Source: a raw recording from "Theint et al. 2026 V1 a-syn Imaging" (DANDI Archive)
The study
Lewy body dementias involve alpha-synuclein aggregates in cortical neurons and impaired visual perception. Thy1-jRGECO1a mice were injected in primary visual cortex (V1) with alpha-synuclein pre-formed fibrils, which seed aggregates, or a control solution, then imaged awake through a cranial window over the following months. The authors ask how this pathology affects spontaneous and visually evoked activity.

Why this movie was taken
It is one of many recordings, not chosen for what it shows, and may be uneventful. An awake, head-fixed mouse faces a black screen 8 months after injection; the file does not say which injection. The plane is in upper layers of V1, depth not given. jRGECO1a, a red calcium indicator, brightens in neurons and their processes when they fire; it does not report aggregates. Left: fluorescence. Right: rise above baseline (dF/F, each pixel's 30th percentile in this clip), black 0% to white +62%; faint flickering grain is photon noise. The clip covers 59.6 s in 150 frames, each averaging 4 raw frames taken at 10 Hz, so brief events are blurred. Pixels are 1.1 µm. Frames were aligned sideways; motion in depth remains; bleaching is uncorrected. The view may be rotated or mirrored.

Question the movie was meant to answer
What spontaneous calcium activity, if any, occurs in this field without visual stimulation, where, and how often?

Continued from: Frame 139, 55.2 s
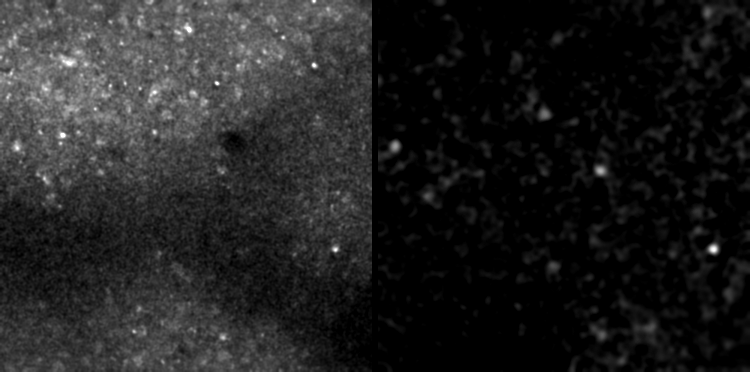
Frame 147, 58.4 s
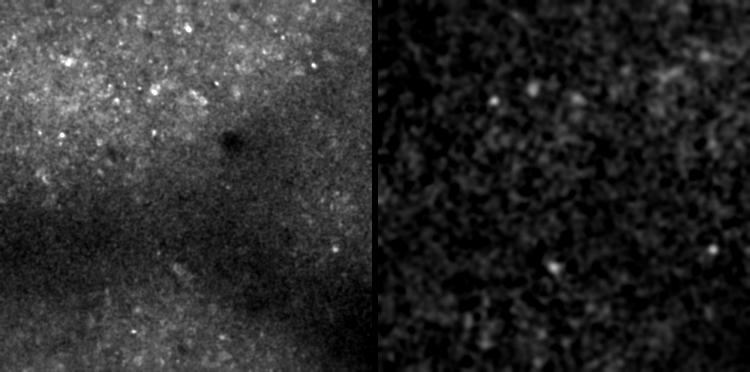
The network falls to its lowest level, then scattered cells become active again. The body below the round gap is only a remnant by 55.6 s, as expected of calcium clearance, while the cell about 30 µm from the strong soma of 53.6 s strengthens and is quiet by 56.0 s. From 56.0 to 56.8 s dF/F sits about 4–7% below baseline everywhere, shadow included, and no strong compact event stands out. Somata and puncta keep their usual pattern, so this most likely reflects a real trough in shared input after the large rise at 53.6 s; synaptic inhibition or depression could contribute, but nothing here reports either.

From 57.2 s the neuropil recovers. A body near the bright neuropil's margin and another at the far patch's outer edge rise strongly at 58.0 s and are gone at 58.4 s, consistent with brief firing. The margin body was also active at 19.6 and 47.6 s.

The flanking punctum weakened abruptly at 55.6 s, vanished, and returns at 58.4 s as the soma at the far patch's near margin strengthens again. Renewed firing could explain both, but the punctum's long raised phase followed the movement at 52.4 s, so a small change of depth remains possible for it.

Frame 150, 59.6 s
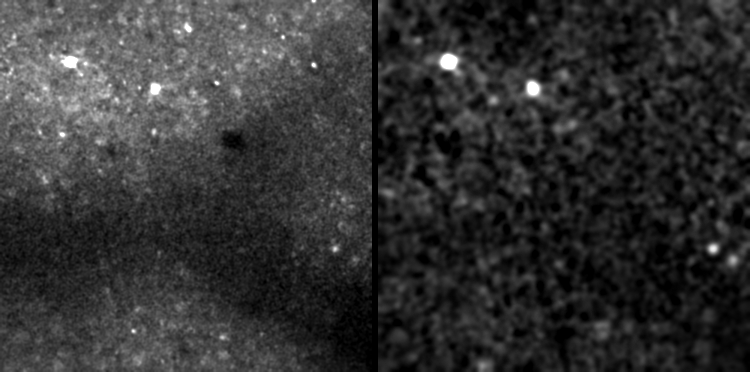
Two somata in the brighter neuropil end the clip with some of its strongest rises, but on different schedules. One builds from a faint rise at 58.8 s to the top of the dF/F scale by 59.6 s, as if successive spikes added calcium faster than it was cleared. The other, modestly raised at 58.4 s, dips, recovers weakly at 59.2 s and jumps to the top within one frame. Both are soma-sized and had fired before at the same places, together at 53.6–54.0 s, so firing is likelier than depth motion, although the clip ends before any decay can test this. A third body nearby stays moderately raised from 58.4 s, and an elongated structure rises at 59.2 s.

The neuropil dips at 58.8 s and then climbs to about 8% by 59.6 s, so this firing again coincides with broader input, as at 53.6 s. The fit to the usual tissue pattern loosens slightly at the end, so a small movement may be under way.

The far-patch soma fades by 58.8 s while the flanking punctum stays raised, which weakens a single-depth explanation. The punctum dims at 59.2 s, then strengthens beside its neighbour, a pairing like that at 52.8 s. Each has also risen without the other, the punctum at 26.8 s and the neighbour at 19.2 s, so they are probably separate structures.

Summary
In upper-layer V1, excitatory neurons receive recurrent, long-range and arousal-related input even without visual patterns. Spiking admits calcium, which jRGECO1a reports until it is cleared. Here small, changing sets of structures brightened, most of them about 7–10 µm wide and the clearest ones rings around a dark nucleus, so many are probably cell bodies. Meanwhile the neuropil rose and fell across the whole field, usually within about 7% of baseline.

Isolated rises (1.2 s; a pair at 6.0 s) gave way to a busier, staggered spell at 8.0–11.2 s. Firing clustered again around 14.4–14.8 s and 22.0–22.4 s and was nearly silent at 26.4 s. A neuropil lift peaked at 29.2 s and had mostly gone by 30.0 s. Scattered cells then took turns, with strong single events at 36.0, 40.8–41.2 and 44.0 s, before neurons near the far patch rose at 50.8–52.0 s. A brief tissue movement at 52.4 s was followed by the largest event, at 53.6–54.0 s, when the neuropil rose by about 15% and the most cells were active. A trough at 56.0–56.8 s followed, and two somata reached the top of the scale at 59.6 s.

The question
Yes, spontaneous calcium activity occurs. Local rises of more than 25% appeared at about 150 sites, roughly 300 times in the minute, whereas no equally large local fall was found, so noise does not explain them. About half lasted one averaged frame (0.4 s) and five in six lasted at most two. Some 80 sites rose once and about 65 rose two to seven times. They were spread through the brighter neuropil, the field's edges and the far and flanking patches; the shadowed band gave few, but its dimness hides activity. These counts are approximate: averaging hides brief spikes, and neighbouring cells may be merged or split. The tissue pattern stayed steady until 52.0 s, so depth motion is a serious concern mainly at 52.4–54.8 and 59.2–59.6 s. The field-wide lifts are most likely neuropil calcium, because stable puncta did not brighten in proportion. Neither injection nor an effect of pathology can be inferred.

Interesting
1. Two bodies about 200 µm apart in the brighter neuropil rose together at 6.0, 22.0–22.4 and 46.0 s, and weakly at 28.8 s. Their time courses correlated at 0.72, against at most 0.30 when one was shifted in time. They may share input. Confidence is moderate, since the pair was noticed after the fact. A longer recording would test whether it recurs.

2. The largest neuropil rise followed the tissue movement by about 1.2 s and was itself followed by a trough. A movement or arousal bout could drive all three. Confidence is low: it happened once, other lifts came without visible movement, and in darkness most V1 excitatory neurons respond little to running [PMC5030095]. Pupil, running and whisking records, alongside a calcium-insensitive fluorophore, would test it.

3. Several bright puncta, about 4–6 µm wide in the image, stayed almost constant while cells and neuropil around them changed. They may be lysosomal jRGECO1a, a known accumulation that does not respond to calcium [PMC4846379]. Confidence is moderate. One punctum in the flanking patch behaved differently, flashing at 26.8 s and staying high from 52.8 to 55.2 s, so it could be an active neurite or a spot moved by depth. LAMP1 staining of the same tissue would test this, and masking lysosomal spots might sharpen event counts.

